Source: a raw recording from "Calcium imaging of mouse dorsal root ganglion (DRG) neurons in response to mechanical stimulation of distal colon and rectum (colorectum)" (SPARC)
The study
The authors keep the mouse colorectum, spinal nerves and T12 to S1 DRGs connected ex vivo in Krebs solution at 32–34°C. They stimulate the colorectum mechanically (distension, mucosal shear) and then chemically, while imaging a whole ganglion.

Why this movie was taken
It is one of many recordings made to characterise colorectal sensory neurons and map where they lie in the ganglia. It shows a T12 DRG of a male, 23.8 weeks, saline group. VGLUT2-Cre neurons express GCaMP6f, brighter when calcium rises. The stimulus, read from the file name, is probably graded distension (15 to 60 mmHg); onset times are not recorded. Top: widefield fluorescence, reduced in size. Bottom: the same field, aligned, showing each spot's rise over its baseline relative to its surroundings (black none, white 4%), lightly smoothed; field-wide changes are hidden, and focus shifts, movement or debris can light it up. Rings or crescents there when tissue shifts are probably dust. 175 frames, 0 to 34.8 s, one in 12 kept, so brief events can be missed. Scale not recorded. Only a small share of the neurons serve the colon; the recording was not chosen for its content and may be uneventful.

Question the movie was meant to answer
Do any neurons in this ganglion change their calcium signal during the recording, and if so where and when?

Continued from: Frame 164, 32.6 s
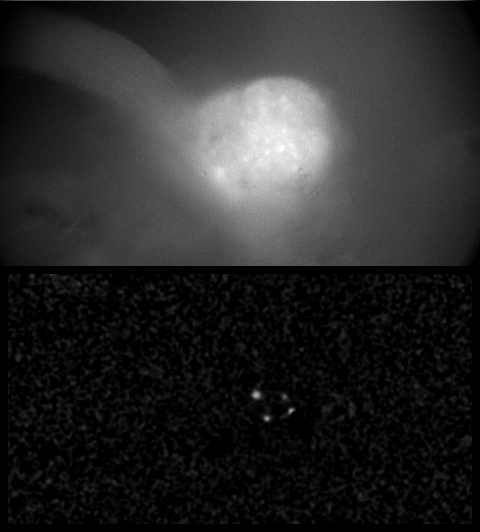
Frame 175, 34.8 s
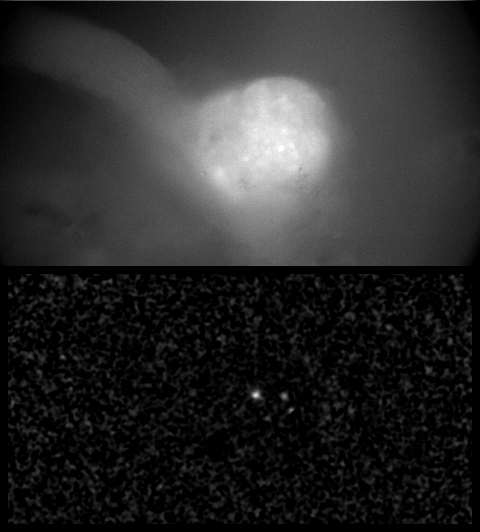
The larger soma near the middle of the ganglion keeps loading with calcium while the second small neuron clears its own. The larger soma pauses at 32.8–33.4 s, then climbs to a peak at 34.0–34.2 s and is only slightly dimmer at 34.8 s, so spikes probably kept arriving for at least 2 s, in two volleys. The second small neuron reaches a second, lower peak at 33.0–33.4 s, then fades to about a third of its maximum by 34.8 s, as expected once firing stops and pumps win. A faint haze at the far margin at 33.6 s passes without disturbing the larger soma.

The neuron beside the old crescent stays raised until 34.4 s and then weakens. The patch grows rounder and slightly stronger, which adds to its slow rise. The nerve-side soma flickers at 33.0–33.2 s and returns to rest. A faint spot appears late between the middle soma and the second small neuron, too weak to call alone.

Overall, several neurons, most near the middle, show convincing, staggered transients, some of them repeated. No synchronous group is recruited, and without stimulus times none can be assigned to the colon.

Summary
DRG neurons carry spikes from peripheral endings to the spinal cord. Spikes that invade the soma open calcium channels, GCaMP6f brightens, then pumps and buffers restore baseline. Here most neurons stay at rest while a few load calcium at different times. The third neuron fires at about 2.2–4 s and 6–8.8 s, strongly at 11.2–15.8 s, and twice more at 16.4 and 17.4 s. The nerve-side soma is raised at the start, then from 13.0 s to about 28 s, and weakly at 31.2–32.4 s. The middle soma follows (21.4–26.6 s), then a small neuron beside the old crescent site (from 26.8 s), a second small neuron (29.6 s to the end) and the larger soma (32.0 s to the end). The third, nerve-side, middle, second small and larger somata lie several soma widths apart, so they are separate cells. The somata stay in register to within a few hundredths of a soma width, so tissue displacement does not explain these signals. The early small spot fades slowly in place over about 24 s. The later neuron adjoins it.

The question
Yes: probably six neurons change their calcium signal, most around the ganglion's middle. They are the third neuron (2.2–18.6 s, in five peaks or groups of peaks), the nerve-side soma (0–5.8, 13.0–28.2 and briefly 31.2–32.4 s), the middle soma (21.4–26.6 s), the small neuron beside the old crescent (from 26.8 s, with peaks at 28.2, 29.6 and 30.6 s), the second small neuron (from 29.6 s) and the larger soma (from 32.0 s, still bright at 34.8 s). The patch near the middle rises slowly from about 10.6 s and stays up; the early small spot and the early patch by debris decline. These slow changes, and the patch below the nerve-side soma, are weaker evidence of firing. The movie answers whether, where and when only partly: sampling misses brief events, and nothing can be assigned to colonic distension without stimulus times. In another recording of the same field, during mucosal shear, the larger soma fires again while the other five stay silent, so its activity is not specific to this recording.

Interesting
1. The third neuron's events start at about 2.2, 6.0, 11.2 and 16.0 s, and the first three grow. Earlier work in a similar preparation used 5 s steps of 15, 30, 45 and 60 mmHg (PMC6513768), so a phasic response to rising pressure is one guess; the smaller fourth event and the uneven spacing argue against it. Intrinsic bursting or rhythmic gut contractions would also fit. Confidence is high that it fires repeatedly, low on cause. Record gut pressure alongside all frames, then cut the nerve or block contractions.

2. Neighbouring somata become active in turn, with partial overlap. Staggered thresholds, independent firing or local coupling through satellite glia are all guesses. Spontaneous firing is a serious alternative: about 10% of neurons were judged active in control mice in another ganglion in vivo (PMC11017743). Confidence is high that the activity is staggered, low on cause. Compare timing across repeated distensions, and with gap-junction block.

3. The nerve-side soma holds its signal for about 13 s, then clears it over about 3 s to the same level as in its earlier silence. Slowly adapting firing or spontaneous tonic firing could explain the plateau. Focus drift is unlikely, because specks and somata nearby keep their contrast and position. Confidence in neuronal firing is moderate to high, low on its source. Record spikes from its axon during held distension.

